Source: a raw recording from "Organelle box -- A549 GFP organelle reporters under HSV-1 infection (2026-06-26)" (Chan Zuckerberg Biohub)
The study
Live A549 human lung adenocarcinoma cells, each well carrying one GFP-tagged organelle marker, are filmed uninfected or after adding mCherry-tagged herpes simplex virus 1 (HSV-1) at MOI 3, on a spinning-disk confocal.

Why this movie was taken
It is one of 32 infected fields (wells B2, C2) for the chromatin marker H2BC21, alongside 9 uninfected fields (well A2); it was not chosen for what it shows. This field is in well C2, with virus. Top left: GFP-H2BC21 (chromatin), a maximum projection that may not span the cells' whole depth. Top right: label-free phase, one plane. Bottom left: the virus's mCherry, which fills infected cells, one plane. Bottom right: Hoechst (DNA), one plane. There are 7 frames, at 0, 3, 6, 9, 12, 15 and 18 h after virus was added; 0.352 µm per pixel. Cells can move, divide or detach unseen between frames. Fluorescence has fixed contrast and gamma 0.7, and the brightest parts can saturate. Bleaching, drift and focus are uncorrected. Fields of one well may overlap and are not independent replicates.

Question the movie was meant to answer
Do chromatin, DNA stain, cell shape and viral mCherry signal change over 18 h after HSV-1 is added, and if so when and in which cells?

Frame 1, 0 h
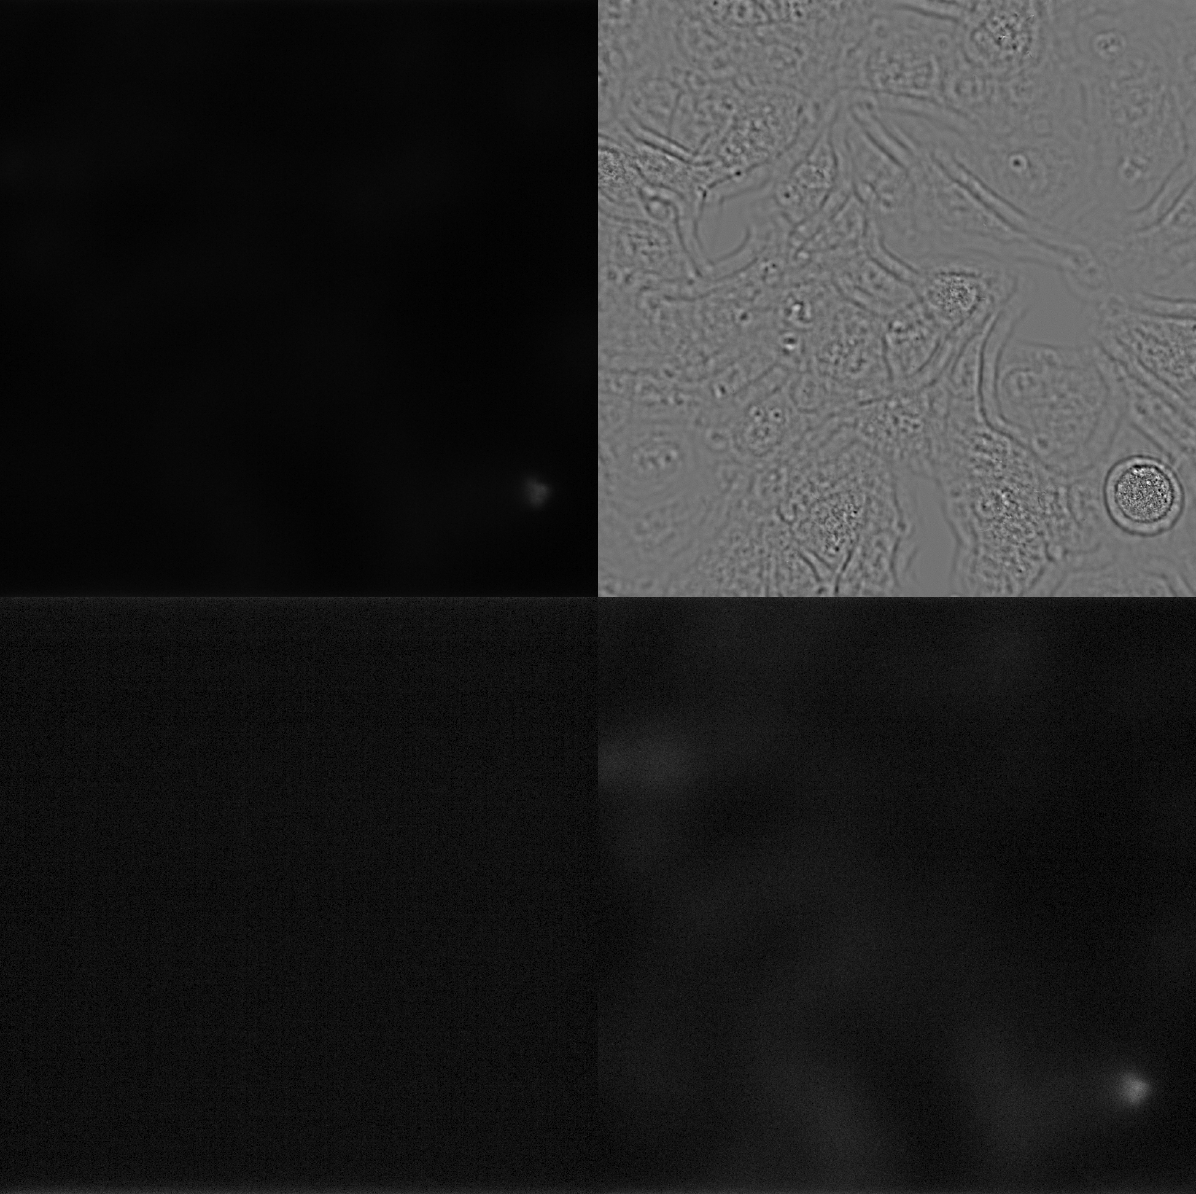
These A549 cells are epithelial lung cancer cells that grow as a flat, adherent sheet. In their nuclei, histone H2B and its GFP-tagged copy, GFP-H2BC21, help wrap DNA into nucleosomes, while Hoechst reports the DNA itself. HSV-1 replicates in the nucleus: in other work, incoming capsids deliver the genome through nuclear pores, viral genes are expressed in waves, and growing replication compartments push host chromatin to the nuclear edge. The experiment asks whether and when that takeover shows here, with mCherry reporting viral gene expression in each cell.

At 0 h the sheet looks healthy, with spread, closely apposed cells, thin extended edges, a few cell-free gaps, and nuclei with nucleoli visible by phase. No cell shows mCherry above background, as expected before viral proteins have been made; this does not tell us which cells have taken up virus. One cell has rounded up and holds a compact mass positive for both H2B and Hoechst, so it is probably in mitosis, although a dying cell could look similar. The flat cells' chromatin is only a faint haze, probably because their nuclei are out of focus, so it cannot yet serve as a sharp baseline.

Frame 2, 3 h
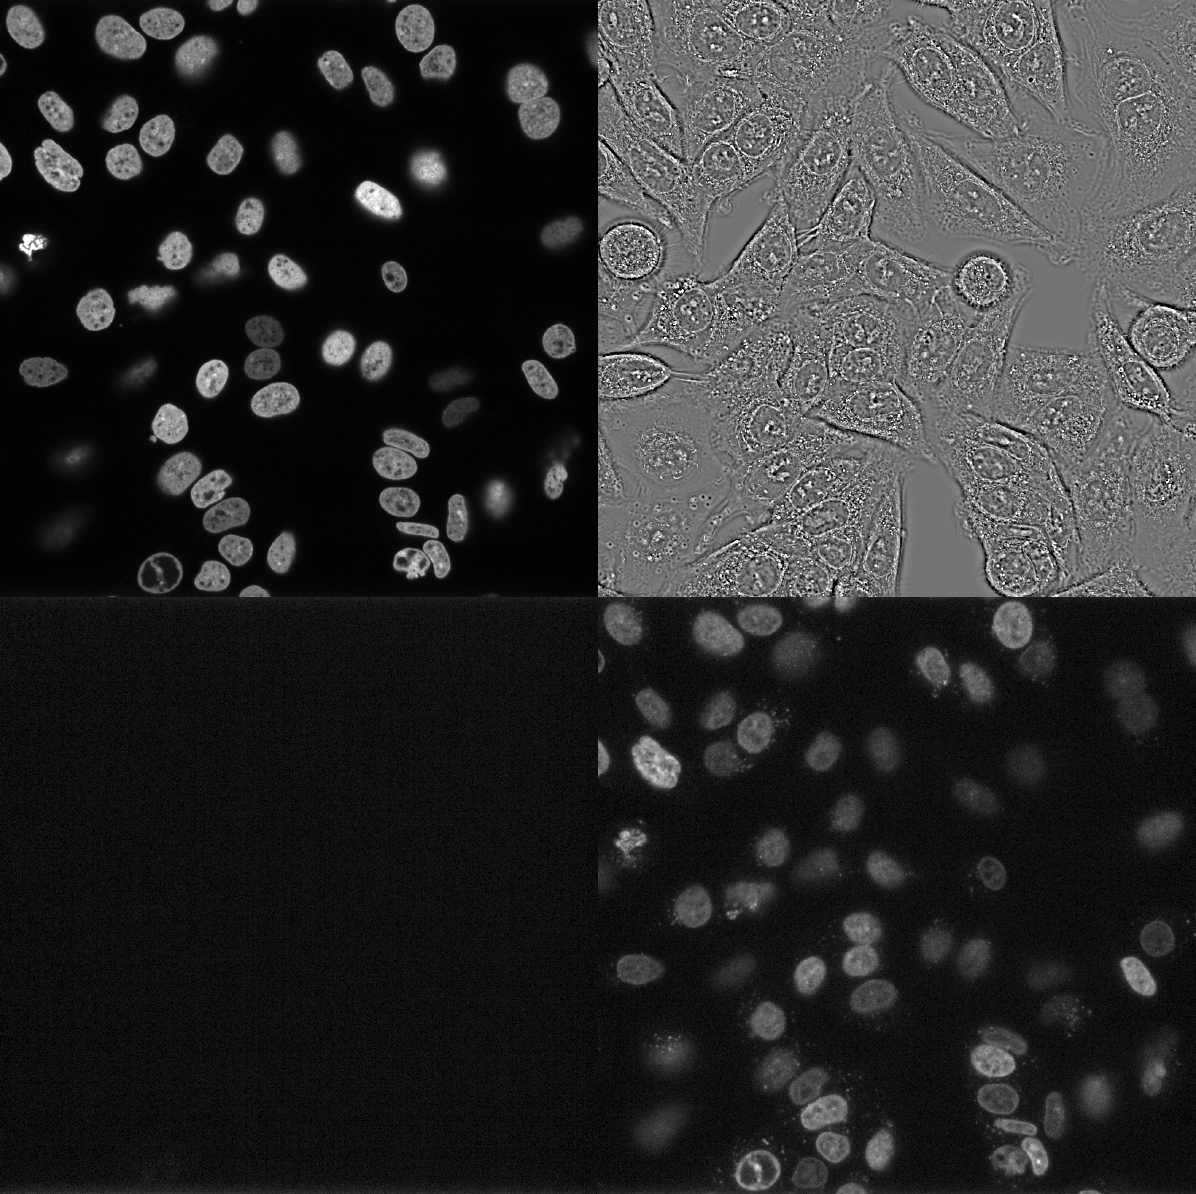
Most cells still keep ordinary interphase chromatin at 3 h. GFP-H2BC21 fills their nuclei with fine texture interrupted by dark, nucleolus-like spaces, Hoechst shows matching nuclei, and the sheet remains attached. The nuclei's apparent gain in signal since 0 h mainly reflects better focus, not histone synthesis, so this frame is the more useful baseline.

One cell stands out: H2B and Hoechst are both confined to a thin nuclear rim and a central strand. Viral replication compartments displacing host chromatin could produce this pattern, but it would be early and advanced for 3 h. mCherry there is only a trace above background, so infection is only suggested. A nucleus in another cluster, with large voids and lobes, could instead be damaged or dying.

The cell that was round at 0 h is no longer evident there; it may have divided, flattened or moved. Another rounded cell holds compact, irregular chromatin, consistent with mitosis or death. Two more cells have rounded up around intact interphase nuclei, so their rounding is not mitotic and may be an early loss of adhesion; neither shows mCherry.

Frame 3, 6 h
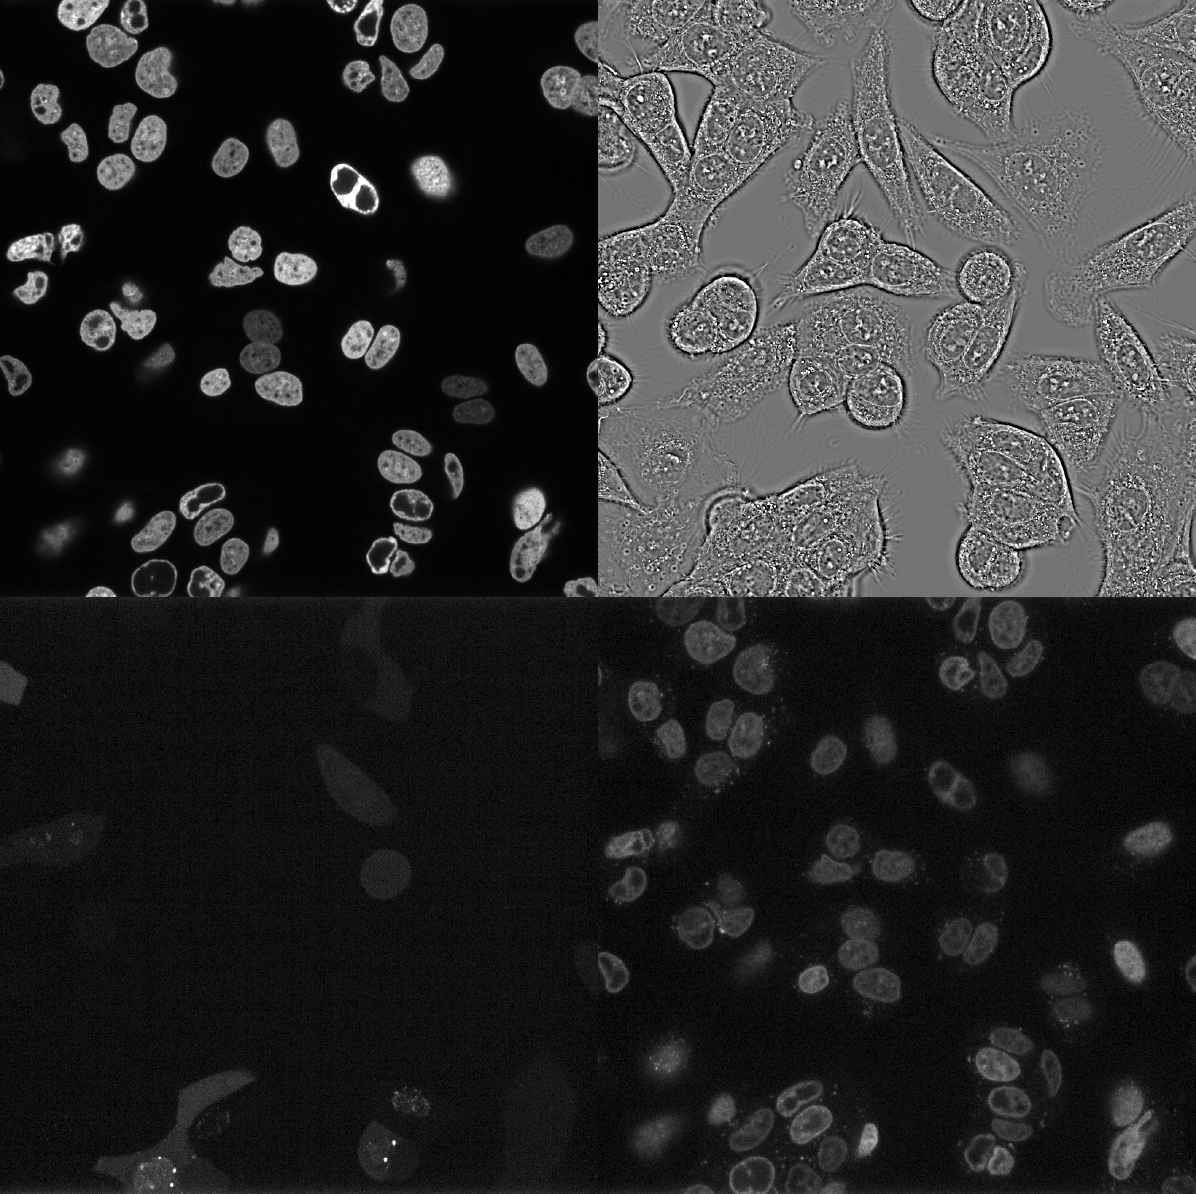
Viral gene expression has become detectable in a subset of cells, about a quarter of nuclei, and in several of them host chromatin is being displaced. The elongated cell whose nucleus was evenly filled at 3 h now has two large H2B-poor spaces separated by a chromatin bridge; Hoechst shows the same pattern, and mCherry fills the cell. The nucleus that was already rim-like at 3 h has lost most of its central strand and its cell is now mCherry-positive, supporting infection. The lobed nucleus, which I thought might be dying, probably corresponds to one now hollowed in an mCherry-positive cell, so infection fits better.

Expanding replication compartments probably occupy these spaces, but no marker here identifies them. The order of the two signs differs between cells: a few hollowed nuclei show little diffuse mCherry, yet a nucleus in the upper cluster and one in the spread lower cell are still evenly filled inside mCherry-positive cells. mCherry puncta overlie some altered nuclei; they could be assembly sites or aggregates.

Many nuclei remain ordinary, so infection is asynchronous. Cells are also retracting and rounding, and the sheet's cover has fallen from about 93% of the field at 3 h to 78%, including around cells without evident mCherry.

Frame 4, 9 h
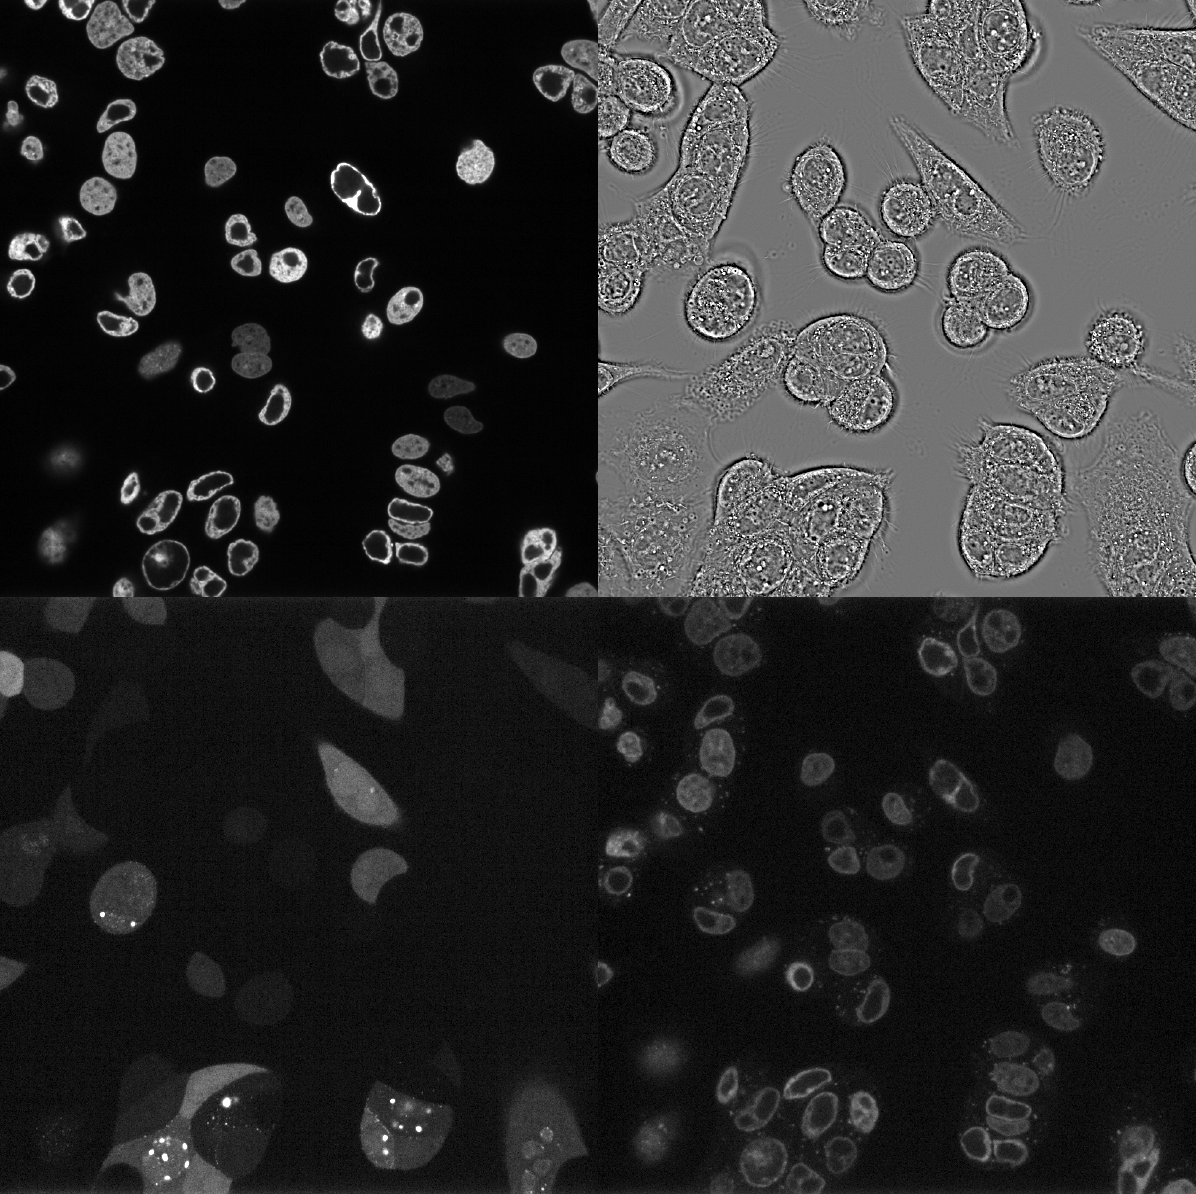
Host chromatin displacement has spread to about half of the nuclei and advanced within those already affected. Several nuclei in the lower clusters that were evenly textured at 6 h now have H2B confined to a rim around one or two large spaces. Hoechst forms matching rims, so DNA as well as histone is redistributed. In the elongated mCherry-positive cell, the spaces have enlarged, the chromatin bridge has shrunk and the reporter is brighter.

Most hollow nuclei already belong to mCherry-positive cells, several only faintly, so both changes usually appeared within the same three hours. A few have no detectable mCherry, and there displacement came first. Two other nuclei have a single sharp void in otherwise ordinary chromatin, perhaps an early replication compartment, though an enlarged nucleolus is possible. Bright mCherry puncta within a very hollow nucleus have grown and multiplied since 6 h, and mCherry is enriched in chromatin-poor spaces of another cell, which strengthens the replication-compartment reading without proving it.

Many cells have retracted into compact clusters. Two rounded neighbours separated by a cleft at 6 h now share one smooth outline and continuous mCherry around both nuclei; they may have fused, or one may overlie the other. One spread cell rounded with its chromatin still ordinary and no evident mCherry, so rounding alone does not identify infection.

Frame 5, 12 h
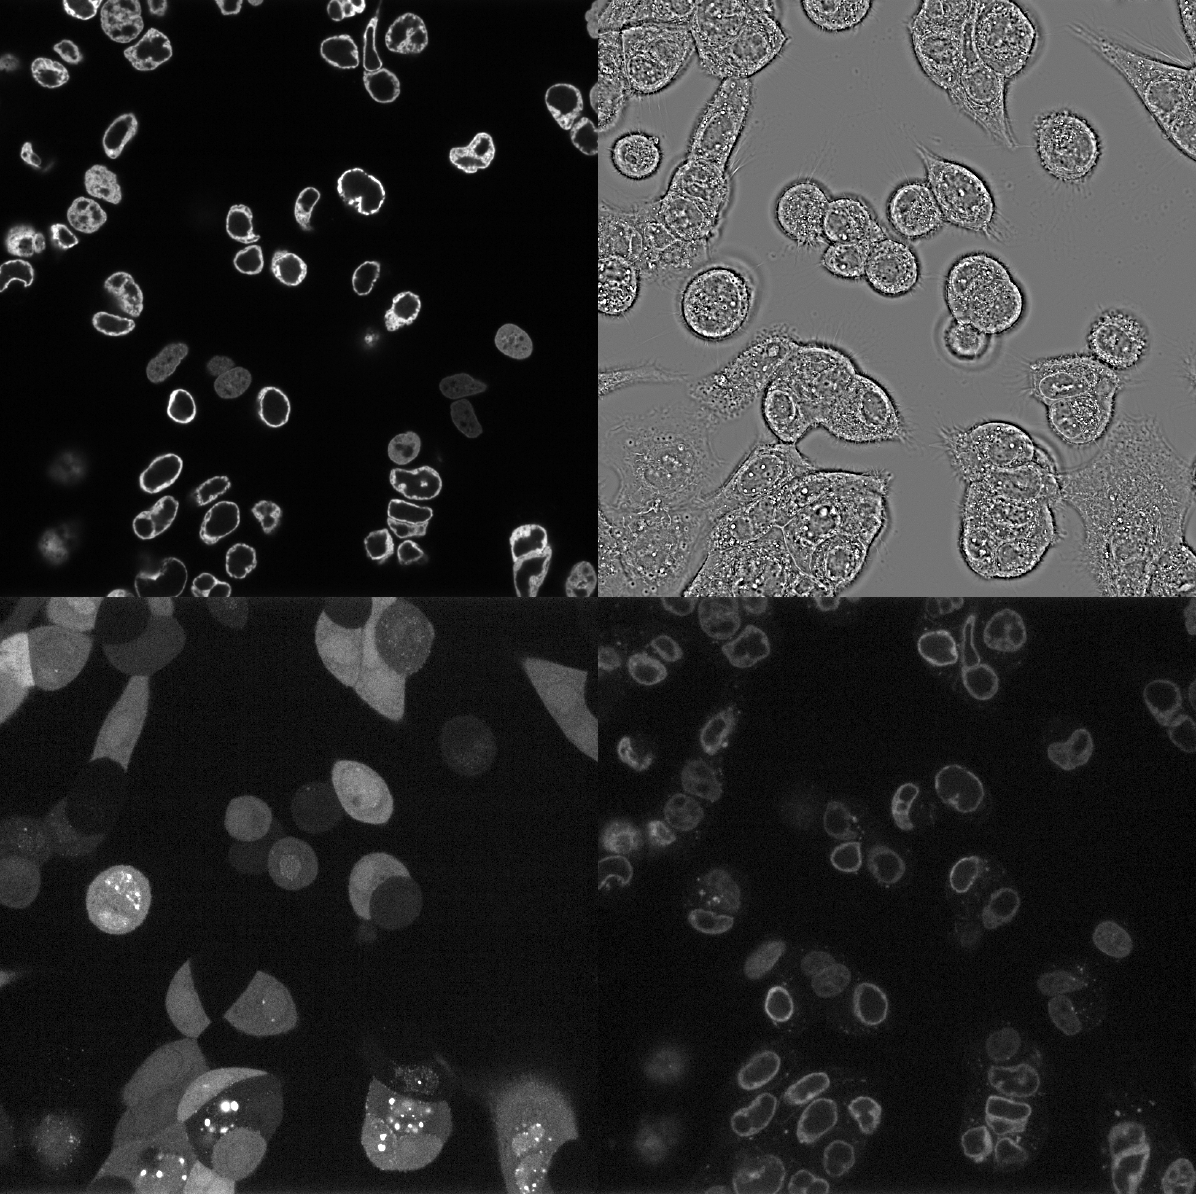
Infection has moved from chromatin displacement into stronger and more widespread reporter accumulation; about three-quarters of nuclei are now hollowed and slightly more are mCherry-positive. Several cells whose nuclei were hollow at 9 h but had little or faint mCherry, including those in the central clusters, are now clearly mCherry-positive, so in these cells strong reporter follows displacement. In the elongated cell, the chromatin bridge is reduced to a short stub on a clumpy H2B rim around what looks like one space, as if two replication compartments were merging, which they do in other work (PMC6546242); the cell has also shortened.

Both nuclei with a single sharp void have hollowed further, favouring an early replication compartment over a nucleolus. In one of them, mCherry is enriched at the void. In the large rounded cell, bright puncta have multiplied over the more textured nucleus while mCherry has built up over the hollow one, perhaps as viral assembly sites or protein aggregates.

The cell that rounded with ordinary chromatin by 9 h now has large voids and faint mCherry, so its rounding may have been an early infection effect. A few cells, some compact, keep ordinary chromatin without evident mCherry.

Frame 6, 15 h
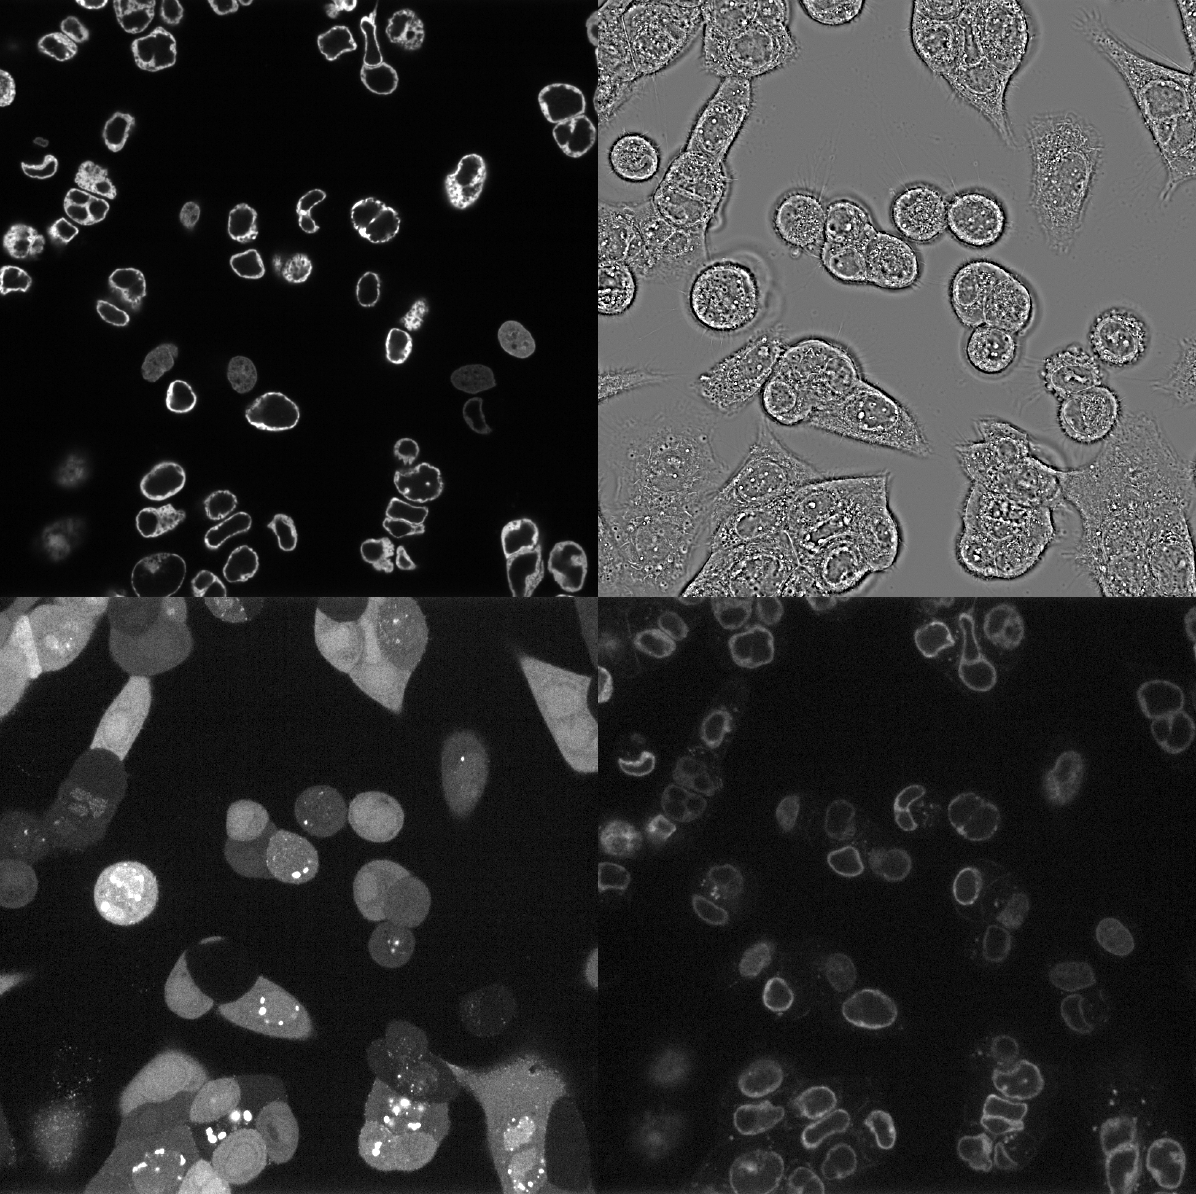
Infection is recruiting late cells while mCherry in cells already affected gathers into more and brighter puncta. Beside the left-hand cluster, a nucleus with textured chromatin at 12 h is now split into several H2B-poor spaces, with mCherry enriched in a matching lobed pattern and only faint in the cytoplasm, probably several replication compartments. Two other nuclei that looked ordinary have hollowed, and their cells show faint mCherry.

Several positive cells gained bright puncta, consistent with viral protein accumulation or aggregation; their identity is unresolved.

The shortened, formerly elongated cell has rounded, yet a thin H2B and Hoechst strand again divides its nucleus. That weakens my 12 h suggestion that its compartments had merged; the strand may have been out of view. Conversely, a rounded, weakly positive cell has spread again, so rounding is reversible.

A mCherry-negative cell wedged between positive neighbours keeps ordinary chromatin, as do a few others.

